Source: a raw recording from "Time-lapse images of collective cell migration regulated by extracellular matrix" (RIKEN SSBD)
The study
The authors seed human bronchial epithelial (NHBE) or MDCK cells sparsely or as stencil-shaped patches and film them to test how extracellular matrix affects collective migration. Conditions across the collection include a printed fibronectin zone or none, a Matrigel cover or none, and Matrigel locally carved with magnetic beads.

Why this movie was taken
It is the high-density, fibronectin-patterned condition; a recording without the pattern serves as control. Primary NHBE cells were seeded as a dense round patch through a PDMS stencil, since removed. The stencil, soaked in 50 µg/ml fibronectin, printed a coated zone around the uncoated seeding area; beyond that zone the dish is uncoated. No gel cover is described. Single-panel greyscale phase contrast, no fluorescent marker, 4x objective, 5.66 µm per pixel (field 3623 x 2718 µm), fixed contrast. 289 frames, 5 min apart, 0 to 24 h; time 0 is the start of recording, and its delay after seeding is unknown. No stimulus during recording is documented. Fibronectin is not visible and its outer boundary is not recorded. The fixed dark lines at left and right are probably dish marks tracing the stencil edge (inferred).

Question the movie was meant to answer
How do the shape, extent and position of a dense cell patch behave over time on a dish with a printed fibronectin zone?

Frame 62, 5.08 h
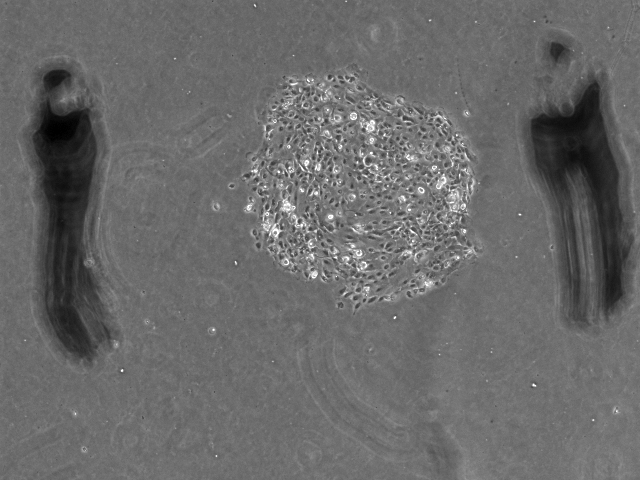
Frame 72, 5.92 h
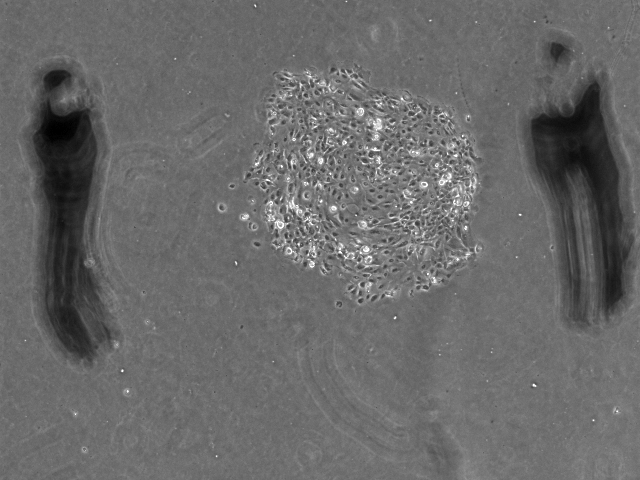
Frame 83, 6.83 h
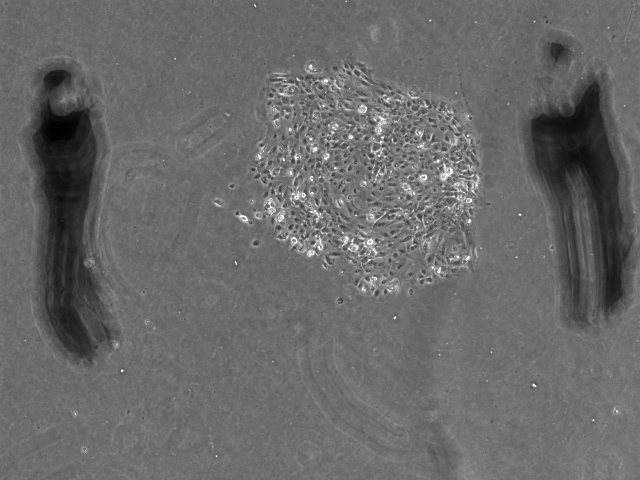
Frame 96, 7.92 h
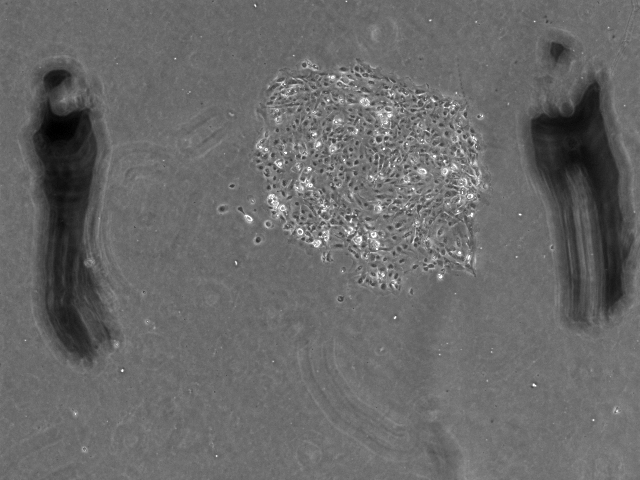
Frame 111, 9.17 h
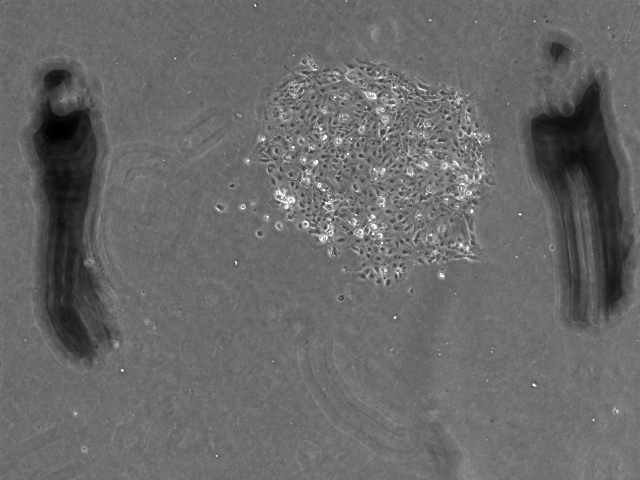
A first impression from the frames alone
The patch crosses from rear-faster shortening to front-led stretching as the rear brakes. Seen: from about 6 to 10 h the rear moves at about 40-50 µm/h, slightly ahead of the front, and area falls by about 6%. By 10-12 h the rear drops to about 25-30 µm/h while the layer behind the front keeps about 30 µm/h, and growth resumes. Leader-driven migration would predict a front that speeds up or a layer that stretches from the start. Inference: translocation includes a partial retraction of the rear, resembling competition between traction and contractility in active wetting and dewetting, and the later change is a regain of rear adhesion or a loss of contraction.

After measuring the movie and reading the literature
Cell patch shrinks from behind, then stretches
In two of two movies of freshly released round sheets of human airway cells, one with and one without a printed protein zone, the back edge for a few hours moved in faster than the front moved out and the sheet shrank by roughly 5 to 16%, after which the back slowed and the sheet grew again.

What cannot be settled comes first. These files hold no force, adhesion or myosin signal, and one movie per condition, so the cause of the retraction is untested. What is seen is motion.

In the main movie the patch spreads on all sides for four hours. Between about 4 and 5 h the cells at the lower left reverse: 67-86% of rear flow vectors had pointed away from the later travel direction, then 4-8%. The sheet moves up and right. From 5 to 9 h the rear fifth exceeds the front fifth by 9-13 µm/h, in 16 of 16 sampled frame pairs; from 10 to 14 h in 0 of 16. Pure synthetic translation gives about 1 µm/h or less, and a synthetic contraction is recovered slightly low. Area falls 5-8% in 6 of 6 segmentation settings, far more than the shed cells cover.

The shrinkage is first a shortening along the path, then mostly a sideways narrowing at 8-10 h. After 11 h the rear slows to 16 and then 5 µm/h while the front stays near 30, and the sheet stretches. The front is only roughly steady, with a low of 23-29 µm/h around 8-9 h. The strictest outline puts the end of the faster rear later, at about 12 h.

The control without fibronectin retracts earlier and more deeply: rear up to 60 against front 36 µm/h, area down 12-16%, then regrowth, with the rear faster in 12 of 12 pairs at 3-6 h and 0 of 8 at 7-9 h. It travels nearly the opposite way on the stage. Printed fibronectin is thus not necessary. Not every stage matches: its early spreading is weak, and its shortening and narrowing coincide. The third movie, an already spread patch, shows neither dip nor sustained travel. The count is 2 of 2 freshly released round patches and 2 of 3 movies, and I claim no wider group.

The nearest paper opened, a theory of monolayers on stiffness gradients, describes contraction with one edge advancing and the other receding faster, then expansion with the receding edge slower. It gives no net travel on a uniform substrate, whereas the control travels without a printed pattern. Spontaneous polarisation or uneven cell-laid matrix could supply the bias; this is inference. Rear cells running faster over conditioned ground would also fit the shortening. Traction maps or mild myosin inhibition would separate these.

Phase contrast is a projection, so thickening at the rear cannot be excluded as part of the area loss; no averaging or excerpting of the raw data is known, and drift and method bias were tested. The parts of the source paper read do not describe this. It is a new case of a known kind.

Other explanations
These overlap with the description above; they concern its cause.

1. Active contraction or dewetting of the rear (first reader), about 40%. For: receding edge, area loss, rear at 46-53 µm/h (59-66 in the control) against its earlier 22-32. Against: no force data.

2. Rear cells run faster over ground already conditioned by the patch while the front is limited by fresh substrate, about 35%. For: front speed varies much less than rear speed; the paper shows fibronectin left where cells had been. Against: does not explain the later slowing of the rear. Not separable here.

3. Printed fibronectin boundary as necessary cause, about 5%. Against: control. It may still change timing or depth; one movie against one cannot say.

4. Shedding, drift or segmentation, under 5%. Against: checks.

5. A chamber-wide event triggering the switch, about 15%. For: both round patches switch within 3-5 h of recording. Against: opposite lab directions; Fig1e shows no such switch, weak because its age is unknown.

6. Thickening at the rear: not measurable in a phase-contrast projection. Bright-cell fraction is higher at the rear than the front but falls from 0.085 (5 h) to 0.059 (10 h).

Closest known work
Nearest opened: PMC8786814 (found; passages read). Theory of cell monolayers with traction and contractility. Same: contraction with one edge wetting while the other dewets faster, expansion with the rear dewetting more slowly, and a regime of contraction then expansion at nearly constant travel speed. Differs: 1D model on a stiffness or traction gradient; on a uniform substrate it gives no net travel, whereas the control travels without a printed pattern; reversal there comes from reaching higher traction. Left as new: seeing this sequence of edge motions in real round patches of primary airway cells without a printed gradient, 2 of 2.

PMC8239002 (opened): same movies, different question.

Not opened (opening lines only): PMC4831833, edge speeds of MCF7 and MDCK monolayers from stencils, including circles; PMC6131553, long-range migration in unwounded keratinocyte sheets; PMC9371707, global displacements of keratinocyte sheets; PMC13404738, tissue-wide extension-contraction in gap closure. From memory, not found by search: migrating aggregates described as giant keratocytes or running spheroids, which may well cover this. A lead, not a test.

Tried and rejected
First segmentation without background subtraction merged dish texture and clipped the right side; replaced in a check. Control masks first merged with the bottom dish mark; redone in a check. First flow script had a syntax error. Shedding, drift and flow-method bias tested and rejected as causes. Axis and frame gap varied. Flow in Fig1e added on recheck. Fibronectin as a necessary cause rejected. Contact with the right dish mark as the cause of braking was considered: braking starts by 10-12 h, when the outline is still short of the mark in the frames viewed; not tested further. Last search refused, budget used. Claim of a stereotyped cycle in fixed order withdrawn after comparing checks.

